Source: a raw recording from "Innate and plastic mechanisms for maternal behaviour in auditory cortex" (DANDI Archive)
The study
The authors image calcium in excitatory or inhibitory neurons of the auditory cortex of female mice while playing pure tones, recorded pup distress calls and calls morphed to be faster or slower. They ask how much of the cortex's sensitivity to pup calls is innate, and how experience with pups and oxytocin shape it.

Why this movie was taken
It is one of many recordings, made to compare the same kind of imaging before, during and after co-housing with a mother and litter. This mouse (NV43, C57BL/6, virgin female) is at baseline, pup-naive. Prototypical pup calls (those with the most common interval between syllables) were played; sound times are not stored. In vivo two-photon imaging of a calcium indicator (type not recorded) in excitatory neurons; a cell brightens as calcium rises with firing. One grey panel, 232 frames about 0.26 s apart, 0 to 59.14 s, cut from raw frames 88-321 of 1220. Each frame is a running mean of 3 frames (0.8 s), lightly smoothed, so fast events are blurred. Contrast is fixed; motion and bleaching are not corrected. Scale not recorded; the picture may be rotated or mirrored. The excerpt was not chosen for its content and may be uneventful.

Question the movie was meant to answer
Which excitatory neurons, if any, change in brightness while prototypical calls are played to a pup-naive female, and when?

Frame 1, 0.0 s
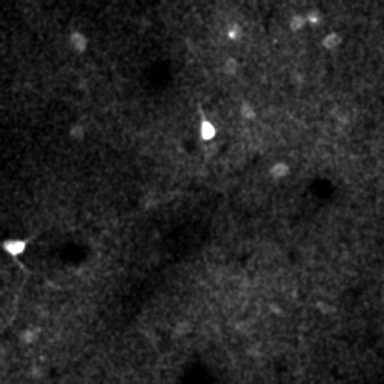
Excitatory neurons of a pup-naive female's auditory cortex lie here in a mesh of dendrites and axons, the faintly glowing neuropil. Sound normally reaches such cells from the cochlea through the auditory thalamus and local cortical connections. When a neuron fires, voltage-gated channels admit calcium, which the indicator binds, so its soma brightens quickly and fades as calcium is pumped out. The experiment asks which cells respond to prototypical pup calls before any maternal experience. In other work, excitatory neurons in the upper layers of auditory cortex fire sparsely, so only a few may respond.

At this moment most labelled cells look to be at low calcium. About a dozen somata stand just above the neuropil, several as pale rings, as expected when the indicator stays in the cytoplasm and out of the nucleus. Two neurons are far brighter, filled to the soma's centre and out along thin processes. Strong firing could do this, but heavy indicator expression or poor calcium control in an unhealthy cell is at least as likely; being saturated, they could hide further rises. The round dark gaps and the oblique dark band are probably blood vessels or their shadows. One frame cannot separate activity from expression, so this serves as the baseline for later changes.

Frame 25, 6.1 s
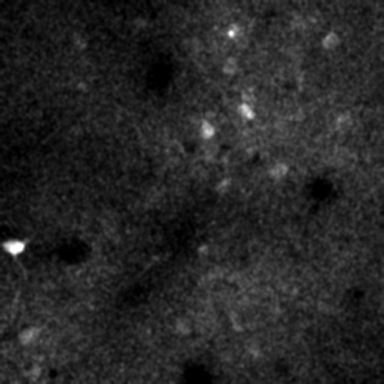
The neurons are firing in separate bouts, not as one population. Both very bright cells lost calcium, so the suspicion of fixed over-expression or ill health is weakened: firing explains much of their brightness. The cell at the edge dimmed over about 4 s, then brightened sharply by 6.1 s with its processes lit again, which suggests a new burst. The central neuron stayed bright until about 4 s and then fell steeply, as expected when spiking stops and pumps clear calcium.

Near 1 s, a neuron below the edge cell brightened along with the branches around it. The branches faded within about a second, while the soma decayed over several. These are probably its dendrites, invaded by back-propagating spikes; thin branches clear calcium faster than a soma. A soma just below it was also raised by 2 s.

By 6.1 s the central neuron's neighbour had brightened, while two adjoining somata near the upper edge had faded. Without sound times, call-evoked and spontaneous firing cannot be separated.

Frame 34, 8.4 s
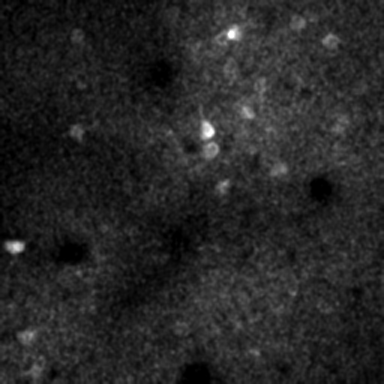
The excitatory neurons are still firing in small, staggered groups. By 6.7 s, the cell below the central pair and the bright upper cell gained calcium; the first then decayed slowly, as expected after a short burst, while the upper cell stayed high, suggesting continued or renewed firing. A soma far to the side of the central group emerged by 7.7 s, along with a fainter one near the upper edge.

The central, teardrop-shaped neuron faded until about 7.2 s, then climbed steeply to 8.4 s, when a process from its tip lit up, probably a proximal dendrite invaded by back-propagating spikes. The cell touching it rose almost together with it. Its clear ring, with a dim nucleus, suggests its own calcium rather than spillover light. The two may share input, but smoothing hides who led.

The edge cell and the central neuron's earlier-active neighbour dimmed meanwhile, so this is not a field-wide drift in focus. Any link to calls remains untested.

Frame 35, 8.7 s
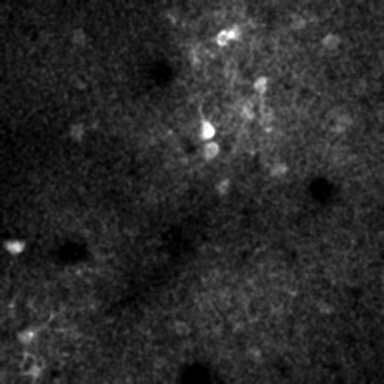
Several separated excitatory neurons gained calcium almost together, a more coincident episode than the staggered firing before. The dim partner in the upper pair became a bright ring with a dark nucleus, so its own cytoplasmic calcium probably rose. A soma between that pair and the central pair also brightened, with a faint process trailing from it. Far away, the two neurons below the edge cell rose modestly as thin branches lit around them, much as near 1 s, again probably dendrites invaded by spikes.

Neuropil around the upper group brightened too, suggesting active dendrites or axons there. The central neuron kept climbing, while the far-side soma and the one near the upper edge dimmed, so this involves a subset of cells. Shared input, from a call or a spontaneous network event, could explain the coincidence. Averaging hides the firing order, and a brief focus shift remains possible, though the persisting somata keep their outlines.

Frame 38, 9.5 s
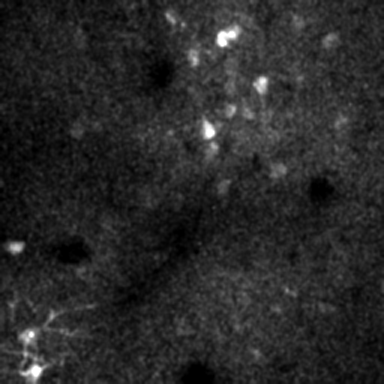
The two neurons below the edge cell now carry a strong part of this episode. By 9.0 s both had gained much calcium, the lower becoming the brighter, and branches extending well beyond their somata lit with them and were still visible at 9.5 s. The earlier modest rise was therefore the start of a larger response, probably bursts of spikes invading the dendrites. Branches from the two cells overlap, so some cannot be assigned to one soma.

The soma between the upper and central pairs peaked around 9.0–9.2 s; its trailing process then faded while the soma stayed high, again consistent with faster clearance from thin branches. The upper pair's partner rose further, its bright centre now filling the ring. A soma beside the round dark gap and another beside the central neuron gained calcium too, as the cell touching the central neuron dimmed.

Neuropil around the upper group peaked near 9.0 s, almost half above its earlier level, while distant neuropil hardly changed. This suggests dense local activity in axons and dendrites; a focus shift would be expected to disturb distant tissue too. The episode's trigger remains unknown.

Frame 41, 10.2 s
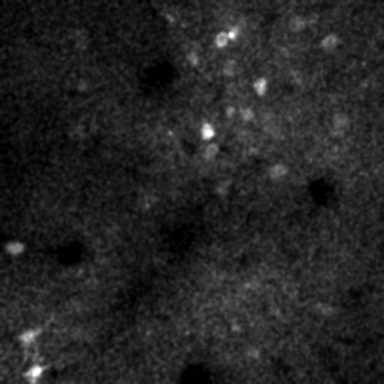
The coincident episode is winding down, and no neuron shows a convincing new rise. In the two neurons below the edge cell, the long thin branches faded mostly by 9.7 s and were almost gone by 10.0 s, leaving the processes close to the somata. The upper soma also dimmed, while the lower stayed very bright. This fits spiking that has slowed or stopped: thin dendrites, with much membrane for their volume, pump calcium out sooner than the soma, where slow indicator decay also prolongs the signal. The soma between the upper and central pairs declined more gradually.

Calcium in the upper pair's partner fell by almost half from its peak, and its dark centre reappeared simply because the soma is no longer bright enough to hide it. Neuropil around the upper group settled back as well, so the local wave of activity is ending in processes and somata alike. The central neuron lost its tip process, again ahead of its soma, which is still bright, so activity there may be continuing. A small focus change cannot be excluded, but the smooth declines do not require one.

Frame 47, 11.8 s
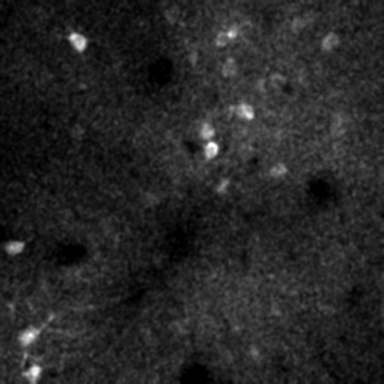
A neuron that had barely stood above the neuropil, isolated on the far side of the round dark gap from the upper pair, has fired strongly. Its soma rose from about 10.5 s to a peak near 11.3 s, when thin processes lit up around it. By 11.8 s these had faded and the soma had begun to dim, which suggests a brief burst invading the dendrites, followed by clearance.

A second, later group then gained calcium near the centre. From 11.3 s the cell touching the central neuron brightened steeply around a dimmer nucleus, together with a nearby soma toward the upper pair and, more weakly, the cell below. The two neurons below the edge cell also fired again, the upper with its branches relit by 11.8 s. The central neuron had dimmed by 11.0 s and did not rise with its partner, so their earlier joint rise does not imply fixed coupling.

The soma between the upper and central pairs almost vanished, fading smoothly as expected from calcium clearance. The staggered onsets fit sparse firing, whether spontaneous or call-evoked.

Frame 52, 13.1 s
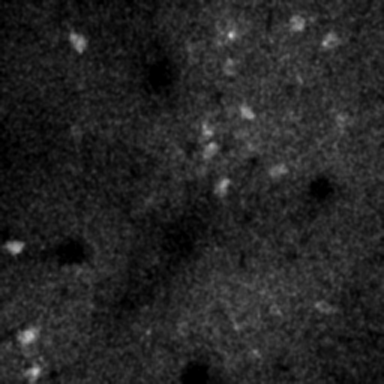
The late central group is now recovering, with calcium falling in most of the neurons that had just fired. The cell touching the central neuron lost most of its rise between 11.8 and 12.5 s, then dimmed more slowly. The soma toward the upper pair faded too, and the isolated neuron kept declining. The lower two neurons lost their processes first and then much of their somatic signal. This fits spiking that has stopped while pumps and exchangers clear calcium and the indicator releases it.

The cell below the central pair is the exception. It went on gaining calcium as its neighbours faded, reaching about three quarters of its earlier peak near 12.8 s, so it probably fired a separate burst. A soma near the upper edge rose weakly around 13 s. A slight focus change could account for that faint rise, but the smooth declines elsewhere do not need one.

The edge cell stayed nearly steady, arguing against a uniform loss of signal. No new coordinated response is evident.

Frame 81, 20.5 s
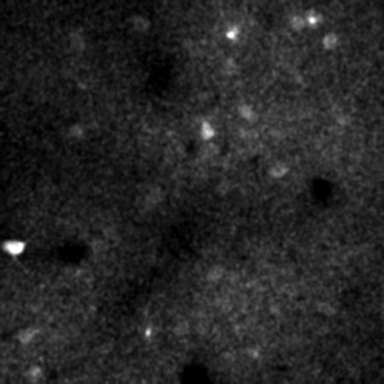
Five scattered neurons first fired in close succession. Between about 13.5 and 15 s the edge cell, the isolated neuron, the lower of the two neurons below the edge cell, the bright upper cell and a soma near the upper edge all gained calcium steeply. The lower neuron lit a process and approached saturation, while its upper neighbour hardly changed. For the isolated neuron this was a second burst, after which it faded almost into the neuropil. Shared input is possible, but so many overlapping bursts could align by chance.

Calcium then cleared until about 18 s. The edge cell, which had lost about half its signal, rose again by 19.5 s and was brighter still at 20.5 s, with a thin process below its soma, suggesting a separate burst.

The central neuron recovered strongly from near invisibility, without its touching partner, between about 19.5 and 20.5 s, and the bright upper cell rose again. A cell beside the near-edge soma flared with them, as did a compact spot far below, possibly a dendrite. Any call trigger remains untested.

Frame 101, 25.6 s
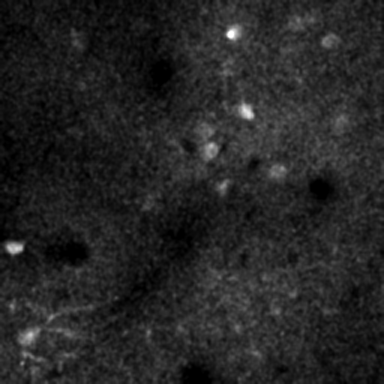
The firing has passed to other cells. The bright upper cell gained more calcium by 21.8 s and held it for about 3 s, suggesting sustained or repeated spiking. Around the same time the cell touching the central neuron brightened with a second soma tucked against its flank, the second being the brighter, and the cell below them rose by 22.5 s. The neuron between the central pair and the bright upper cell followed, climbing steeply between 23.0 and 23.8 s and then staying high, as expected from a burst with continued firing or slow clearance.

The central neuron had lost more than half its signal by 22.3 s, and the flaring cell near the upper edge about as much before a weaker second rise near 24 s. The edge cell declined far more slowly and was still bright, so the three did not share a time course.

Between 24.8 and 25.6 s, the upper of the two neurons below the edge cell brightened as long branches lit around it, while its lower partner stayed dim. This resembles the earlier episodes and probably reflects spikes invading dendrites, this time mainly from one cell.

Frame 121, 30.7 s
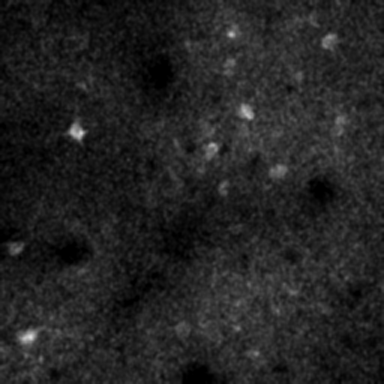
A second isolated neuron, nearer the edge cell than the one that fired near 11 s, has begun a strong response: its soma was indistinguishable from the neuropil at 30.0 s and bright by 30.7 s, with short processes lit at its corners. Calcium entry during a burst probably explains this abrupt rise. It is the far-side soma that emerged more weakly near 7.7 s, so this cell fires repeatedly but rarely.

The upper neuron below the edge cell carried its burst to a peak around 26.4 s, with several branches radiating from its soma. These were nearly gone by 27.4 s while the soma stayed raised, strengthening the case that they are its own dendrites. It rose again, more modestly, alongside the isolated cell near 30.5 s.

The cell touching the central neuron more than doubled its signal by about 29 s and then declined, while the neuron toward the upper pair and the faint cell below rose less. This could be a small joint response, though a slight focus change may contribute. The edge cell and bright upper cell lost calcium gradually. Firing remains staggered, its link to calls untested.

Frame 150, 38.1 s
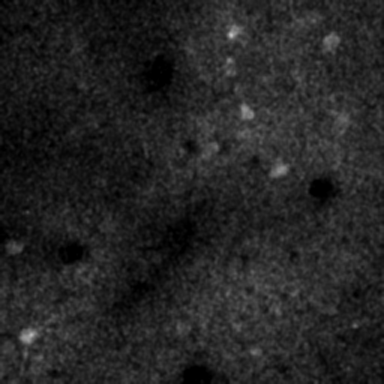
The second isolated neuron has ended its burst. About half of its calcium signal was gone by 32.0 s, its corner processes first, and the soma then merged slowly into the neuropil by about 35.6 s, as expected once spiking stops.

Firing then moved to other cells. The upper neuron below the edge cell rose again at 33.3 s with branches lit, dimmed by 35.6 s, and rose once more to nearly the same height by about 37.4 s, probably a series of brief bursts. The bright upper cell gained calcium steeply from 34.1 s, concentrated in a compact spot, peaked near 34.8 s and then declined, with a slight rise at 37.4 s. This looks like one main burst followed by slow clearance.

The cell that had flared near the upper edge around 20 s brightened twice between 33 and 34.5 s and then faded, while the soma beside it stayed quiet. The cell touching the central neuron rose briefly and weakly near 37 s; a slight focus change could explain that. No population-wide response appears, and call timing remains unknown.

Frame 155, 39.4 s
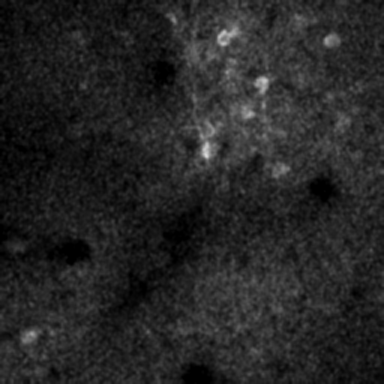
A local group of excitatory neurons from the central pair up to the upper pair has gained calcium in quick succession, after little change until 38.7 s. The soma tucked against the flank of the cell touching the central neuron, between two small dark gaps, rose first, from about 38.9 s, as a long thin process appeared past the central neuron toward the upper edge. This is probably its dendrite, invaded by spikes. The touching cell itself did not rise. By 39.4 s the upper pair's partner had become a dark-centred ring, and a soma between the two pairs, faint at 39.2 s, was bright with a process trailing from it. The one-frame lead is short beside the 0.8 s averaging, so the order is uncertain.

Neuropil around the group rose by about a fifth, while distant neuropil stayed level. The partner and the trailing-process soma are the same two cells as in the 8.7 s episode, again with local neuropil, so shared input may have recruited them again. A focus shift remains possible, but it would not readily brighten only this patch of neuropil.

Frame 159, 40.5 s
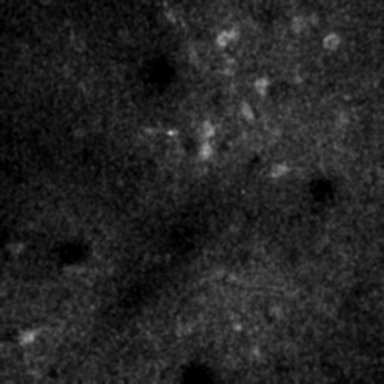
The local episode has peaked and is now subsiding, with calcium falling in all the recruited cells at similar rates. The flanking soma, the one with the trailing process and the upper pair's partner all peaked at about 39.7–39.9 s and had lost roughly a third to a half of their rise by 40.5 s. The first neuron's long process had faded by 39.9 s and the trailing process by about 40.2 s, both while their somata were still visible, again as expected if thin dendrites clear calcium faster. Neuropil around the group dimmed too, suggesting that activity in local dendrites or axons has eased.

A compact spot with a faint process emerged beside the first neuron by 39.9 s and was strongest at 40.5 s, after the somata had peaked. The same spot was lit near 2 s. It is probably a piece of dendrite or axon from a cell elsewhere, active on its own schedule, though a small focus change could also expose it. The smooth, shared decline over a second or more suits indicator decay better than a brief change of focal plane.

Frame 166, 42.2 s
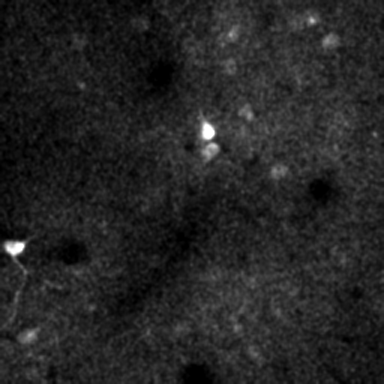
The central neuron and the edge cell have each entered a strong burst, the central one first. The central neuron was faint at 41.0 s but intensely bright with its tip process lit at 41.5 s, and it has stayed so, suggesting continued spiking or slow clearance. The edge cell climbed more gradually from about 41.5 s. Its long thin process, running toward the two neurons below, became visible only by 42.0 s and was clearer at 42.2 s. Spikes invade such processes within milliseconds, so this lag probably reflects accumulating calcium and averaging rather than slow spread. The process could be a dendrite or an axon.

The cell touching the central neuron also rose from about 41.5 s as a clear ring. Stray light from its neighbour is an unlikely cause, since the touching cell stayed dim through the central neuron's first bright spell, so it probably fired too, as near 8.5 s.

The central and edge cells also rose nearly together around 20 s, so shared input is possible, but the edge cell burst without the central one near 14 s. Two coincidences prove little.

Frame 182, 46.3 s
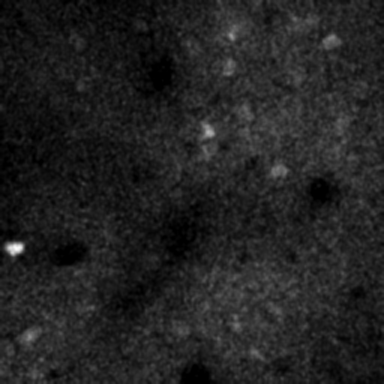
Both bursts are ending, after each neuron was briefly topped up, and calcium is clearing at different rates. The central neuron lost its tip process by 43.0 s as its soma dimmed, rose modestly again to about 44 s, then fell to around half its peak by 45 s and lower still by 46.3 s. The small second rise suggests a few late spikes before firing slowed or stopped and pumps and exchangers took over.

In the edge cell, the long thin process faded from its far end: the distal part was nearly gone by 43.5 s and the stub near the soma by about 45 s. The soma dipped slightly near 43.3 s, reached its highest level near 44.5 s and had lost about a quarter of that by 46.3 s. Faster clearance from thin processes fits this, though a slight focus change may contribute. Saturation hides part of the soma's course.

The touching cell faded gradually. Steady somata nearby argue against a general loss of signal. Apart from these late rises no clear new response appeared, so any calls played here evoked none that is obvious among the visible cells.

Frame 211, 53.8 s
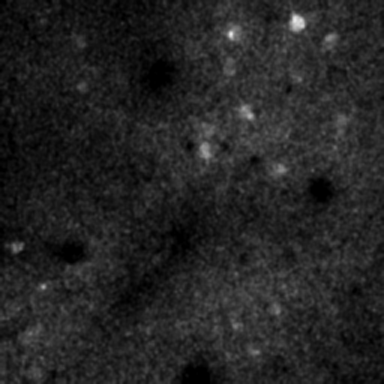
The edge cell has stopped bursting and firing has moved to other neurons. Its soma lost calcium to near the neuropil level by 52.5 s, with no clear new burst. This slow recovery fits gradual extrusion and indicator unbinding after a large calcium load, perhaps prolonged by a few late spikes.

Below it, the two neighbours fired separately: the upper brightened around 47.6 s, the lower with short processes around 50.5 s. Each faded within a second or so, suggesting brief bursts.

The central neuron's neighbour toward the bright upper cell, which had fired near 24 s, rose by 50.2 s, peaked twice between 50.7 and 51.7 s and had lost about half by 52.7 s. The strongest burst then came from the soma near the upper edge: at neuropil level until 52.2 s, it was the brightest cell in view by 53.0 s and had begun to decline by 53.8 s. The bright upper cell and the soma flanking the touching cell also rose by 53.8 s, while the touching cell itself stayed dim. Shared input could explain these late rises, but call timing is unknown.

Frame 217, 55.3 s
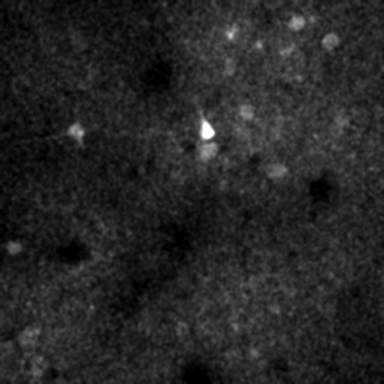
The central neuron has entered another strong burst, and the second isolated neuron, the one that fired near 30.7 s, began firing almost with it. The central neuron was faint until 54.5 s, clearly brighter at 54.8 s, and near saturation with its tip process lit by 55.0–55.3 s, probably because repeated spikes were loading soma and proximal dendrite with calcium. The isolated neuron emerged from the neuropil by 55.0 s and gained further, with short processes at its corners and a faint long one running away from the central group, probably a dendrite or axon.

The touching cell rose modestly from 54.5 s beside its already bright flanking neighbour, so the two together look like one broad soma. Shared input, from a call or spontaneous network activity, could explain the near-coincidence. The edge cell did not join, so its earlier joint rises with the central neuron were not obligatory.

The near-edge neuron continued the smooth decline that began near 53 s, as expected from calcium clearance. A slight tissue movement may alter some outlines, but the two progressive rises with lit processes are hard to explain that way.

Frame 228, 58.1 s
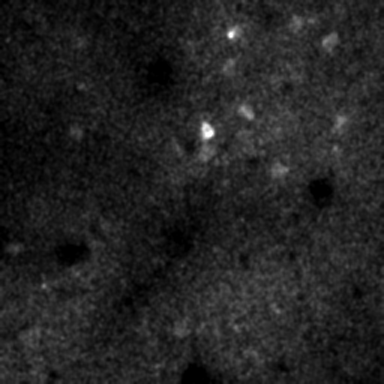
The second isolated neuron fired only briefly, while the central neuron burst twice. The isolated cell's processes were nearly gone by 56.3 s and its soma close to neuropil level by 58.1 s, as expected once spiking stops and pumps clear a modest load. The central neuron lost its tip process by about 56 s and more than a quarter of its somatic signal by 56.6 s. Its soma then climbed back to its earlier height by 57.3 s, with the process faintly relit, before easing by 58.1 s. Renewed spiking explains this better than slow clearance alone.

Meanwhile the bright upper cell gained calcium from about 56.6 s, almost in step with that second rise, again in a compact spot as near 34 s, and was a little dimmer at 58.1 s. This is probably a new burst, the spot perhaps being part of the soma or a proximal dendrite. A faint soma toward the opposite side of the field from the isolated neuron rose weakly, within its usual fluctuation. The touching, near-edge and edge cells stayed low or faded. Activity remains staggered, with no evident population response to calls.

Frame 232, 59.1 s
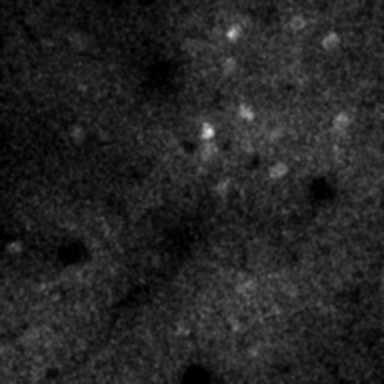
The central neuron is now recovering from its burst. Its soma fell out of saturation from about 58.4 s and kept dimming to 59.1 s, probably because spiking has slowed or stopped while pumps and exchangers remove calcium. The bright upper cell also lost the intensity of its compact spot, which became continuous with a broader soma by 59.1 s. This supports the spot being part of that cell, though a focus shift could produce the same broadening.

A faint soma below the central pair, in the position of the cell that fired near 7, 13 and 23 s, emerged only at 59.1 s. It may be starting to fire again, but one frame is weak evidence and a slight focus change would look the same.

The excerpt ends as it ran, with sparse, staggered bursts and occasional small groups. Several excitatory neurons were clearly active in this pup-naive female, but without sound times none can be called call-responsive.

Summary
Excitatory neurons of auditory cortex receive thalamic and local input. When they fire, calcium enters through voltage-gated channels and brightens the indicator; pumps and exchangers then restore the resting level. In this pup-naive female, firing was sparse and mostly staggered. The central and edge neurons, intensely bright at 0 s, fell close to neuropil level between bursts, so their brightness largely reflected activity. The central cell was high again near 8–10, 20, 41–44 and 55–58 s, the last two each with a second rise; the edge cell near 6, 14, 19–21 and 42–46 s. The two neurons below the edge cell, with probable dendrites, fired together near 9 and 11 s but often separately. Two isolated neurons lie beyond the round dark gap: one fired near 11 and 14.5 s, the other, nearer the edge cell, near 8, 30.7 and 55.5 s. Near 9 and 39.7 s, cells between the central and upper pairs rose with their surrounding neuropil, by almost half and about a fifth, while distant neuropil hardly changed. Thin processes usually dimmed before somata, as expected from faster clearance. Small focus changes may explain some weaker events.

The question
The movie answers this partly: it shows which neurons changed and when, but not whether calls caused the changes. The clearest are the central neuron (bright at 0, 10.2 and 42.2 s, nearly invisible at 30.7 s), the edge cell (bright at 0 and 42.2 s, faint at 59.1 s), the pair below it (10.2 s), the two isolated neurons (11.8 s; 30.7 s), the bright upper cell (about 8, 15, 22–25, 35 and 57.5 s) and the near-edge soma (53 s). The central neuron's neighbour toward the bright upper cell fired near 6.4, 12, 24–30 and 51 s. A different soma, with a trailing process, fired near 9 and 39.7 s together with the upper pair's partner. The touching cell and a soma on its flank overlap, so their weaker changes are less secure. The widest coincidence, near 8–9 s, involved about half of the cells followed; no population-wide response appeared. Without sound times or silent controls, evoked and spontaneous firing cannot be separated.

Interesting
1. The central and edge neurons were bright together at 0, 20 and 42 s, but the edge cell burst without the central one near 14 s and did not join near 55 s. Their rises match only slightly better than when one trace is shifted in time; about 5% of shifts do as well. Shared intermittent input is possible, with low confidence. Longer recordings in silence and with timed calls could tell; paired electrical recording would test for a direct connection.

2. These two neurons had much larger signals than most cells, yet recovered. They may be a highly active minority, as in awake rat auditory cortex, where a few neurons fire most of the spikes (PMC2214813), or may express more indicator. Their fluctuation is certain, its cause is not. Targeted electrical recording with an expression marker would separate the two, and repeated imaging would show whether the difference persists during co-housing.

3. The upper pair's partner and the trailing-process soma were silent except in two episodes, when they rose and decayed together with local neuropil. They may form a small recurring ensemble. A focus shift is less likely, because distant neuropil stayed level, but cannot be excluded near 39 s. In another baseline recording of the same field neither cell rose strongly. Volumetric imaging with a calcium-insensitive label, and repeated call trials, would test whether calls recruit them.

